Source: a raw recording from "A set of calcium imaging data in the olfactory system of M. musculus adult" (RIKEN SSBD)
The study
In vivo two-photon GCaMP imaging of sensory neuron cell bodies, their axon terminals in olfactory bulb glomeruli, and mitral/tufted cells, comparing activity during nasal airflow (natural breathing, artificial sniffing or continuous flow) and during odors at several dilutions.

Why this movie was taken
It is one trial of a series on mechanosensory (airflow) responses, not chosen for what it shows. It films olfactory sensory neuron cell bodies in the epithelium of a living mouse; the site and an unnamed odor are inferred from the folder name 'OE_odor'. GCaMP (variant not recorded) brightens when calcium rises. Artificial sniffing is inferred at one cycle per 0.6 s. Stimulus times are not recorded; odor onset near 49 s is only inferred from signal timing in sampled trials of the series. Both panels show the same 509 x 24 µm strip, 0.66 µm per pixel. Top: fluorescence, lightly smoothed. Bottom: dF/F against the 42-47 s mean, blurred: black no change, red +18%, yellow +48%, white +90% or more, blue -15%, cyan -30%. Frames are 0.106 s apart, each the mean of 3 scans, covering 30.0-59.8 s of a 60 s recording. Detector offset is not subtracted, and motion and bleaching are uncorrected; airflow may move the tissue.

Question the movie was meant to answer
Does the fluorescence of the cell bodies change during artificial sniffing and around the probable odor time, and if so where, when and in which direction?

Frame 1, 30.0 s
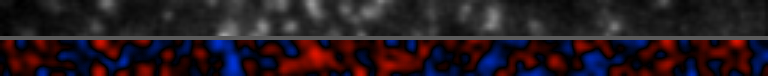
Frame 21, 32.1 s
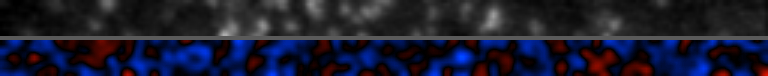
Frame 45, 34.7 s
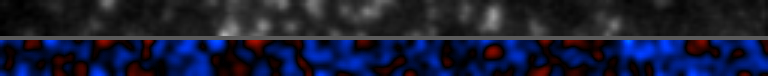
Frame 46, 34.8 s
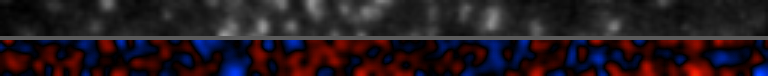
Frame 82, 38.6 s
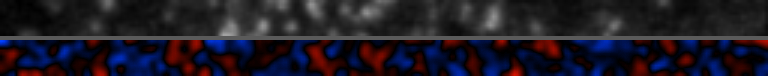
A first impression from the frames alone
Near-uniform 0.6 s rise and fall of dim tissue, only partly explained by a small shift. Dim tissue brightens and dims together by about 2% in every presumed sniff, while a few somata swing with the opposite sign. The opposite signs and the 0.2 µm shift point to movement. But a small shift changes fluorescence most where brightness is steeply graded, and the dim tissue is fairly even, so a shared component may be left over. Candidates (inference) are an optical change from mucus, blood or the airway surface, larger unseen depth motion, or weak mechanosensory calcium in many out-of-focus processes, which is what the study sought. The notes treat the rhythm mostly as one process; it may be two added together.

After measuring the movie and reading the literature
Sniff-locked glow of dim tissue is probably movement
In one living mouse's nose lining, filmed four times, faint tissue between the nerve cells brightens and dims with every artificial sniff, in step with the tissue's movement and with some cells that swing the opposite way, so depth movement is a likelier cause than a nerve signal, though no control was available to prove it.

The question is whether dim tissue between sensory neuron bodies carries its own sniff-locked signal, perhaps weak mechanosensory calcium, on top of movement. The tests that would decide it (airflow off, inert fluorophore, z stack) cannot be run on these files, and all four trials show one field.

The rhythm is real in 4 of 4 trials: a 0.600 s cycle of 1.6% over the strip and 2.6-3.0% in the far right, in a map that correlates 0.91-0.94 between trials. Averaging or smoothing does not produce it: dim pixels 16 µm or more from bright structures swing as strongly. The first reader was right that some somata swing oppositely and that in-plane gradients do not account for the dim term. Dim tissue is not near-uniform, being about twice as strong on the right as on the left.

Two separable processes are not supported. Dim tissue, pooled positive somata, inverted pooled negative somata and y displacement follow one asymmetric waveform, with pooled phases agreeing within about 10 ms in 4 of 4 trials. One pattern holds 99.4% of reproducible sniff-locked variance. Among 22 bright peaks, 10 have a reliable swing, 8 positive and 2 negative; 9 of those 10 keep within 6.4 degrees of the movement, one is off by 15.5, and 12 peaks cannot be judged.

A calcium indicator should lag; GCaMP6f in the bulb was delayed 75-100 ms relative to spikes (PMC7378796). Dim tissue shows no lag behind movement, and a simulated lagging component of one tenth of its amplitude would have removed its small lead. This limits calcium that lags movement, not calcium that coincides with it. A common optical gain as the main source is disfavoured, since bright peaks swing 1.5% on average (interval -0.1 to 3.1) against 5-6% in dim tissue, but a small gain is not excluded.

The best explanation, about 80% likely, is one displacement with a depth or tilt part. Several results weaken it: drift images gave no clear depth signature, non-rhythmic covariation with negative somata falls to -0.10 to -0.29 once more harmonics are removed, left and right dim tissue covary weakly, and odor-time swings did not scale simply with brightness. A possible 0.2% lag in bright pixels is too inconsistent to claim.

Axial motion as a source of false signals is established (PMC7318612); only the tissue and sniff rhythm are different here. The probable source, Iwata et al. 2017, could not be read.

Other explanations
(1) Mechanosensory calcium in out-of-focus processes as the main dim signal, about 6%. For: it is the study's subject. Against: no lag behind movement in 4 of 4 trials, while PMC7378796 gives 75-100 ms GCaMP6f delay relative to spikes; same waveform as antiphase somata. A component lagging movement by 50-100 ms is limited to roughly 10% of the dim amplitude. The delay of calcium relative to movement, rather than to spikes, is unknown, and there was no natural calcium oscillation to serve as positive control.
(2) Common multiplicative gain (laser, blood, mucus, airway optics) as the main source, about 8%. For: mean swing over 22 bright peaks is positive, 1.5% (95% CI -0.1 to 3.1), and residuals covary more with positive than negative somata. Against: that mean is below the 5-6% of far dim tissue; relative swing falls from 4.9% in pixels of the 20th-60th brightness percentile to 0.6% in the brightest 5%, 46% of them negative. A gain of up to about 3% in movement phase is NOT excluded.
(3) In-plane shift alone, about 3%: leaves the dim constant.
(4) Additive stray light or pickup, about 2%: amplitude varies more than fourfold along the strip.
(5) Noise, display scaling or smoothing, under 1%: checks.

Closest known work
Nearest opened: PMC7318612 (passages read). Same: axial motion in two-photon calcium imaging makes ROIs brighten or dim as they move through focus. Differs: cortical boutons, behaving mice, reference volume. It says somata about 10 µm wide change relatively little; here pooled selected somata swing 4-7%. Left as new: only its occurrence at the sniff rhythm in olfactory epithelium, a new place for a known artefact.
PMC12119086 (passages read): GFP signals of sensor size from hemodynamic occlusion; other cause and tissue.
PMC9354957, PMC7335155 (passages read): OSN somata in vivo with NoRMCorre motion correction; no sniff-locked dim signal in the passages read.
PMC7378796 (passages read): sniff-locked OSN inputs in the bulb and GCaMP6f delay.
PMC6597857 (passages read): artificial inhalation; 9.5% of superficial tufted cells and 0 of 89 mitral cells respond to clean air.

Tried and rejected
Gain as the main source: disfavoured, small gain not excluded. In-plane gradients as sufficient: rejected. Leak from somata by smoothing: rejected. Two processes by quadrature map (r = 0.03-0.27 between trials) and SVD (component 2 0.6%, though its map reproduces weakly, r = 0.21). Drift images as z derivative: inconclusive. Odor responders as natural positive control for lag: no clear lagging component, so sensitivity rests on injection. Averaging: each frame is the mean of 3 scans and the gray panel is smoothed; the same filter applies to all pixels, so it cannot create antiphase or align phases, but it blunts the waveform, and row timing was corrected only in a check. The 30-60 s excerpt hides any airflow-free start. A check failed on syntax.

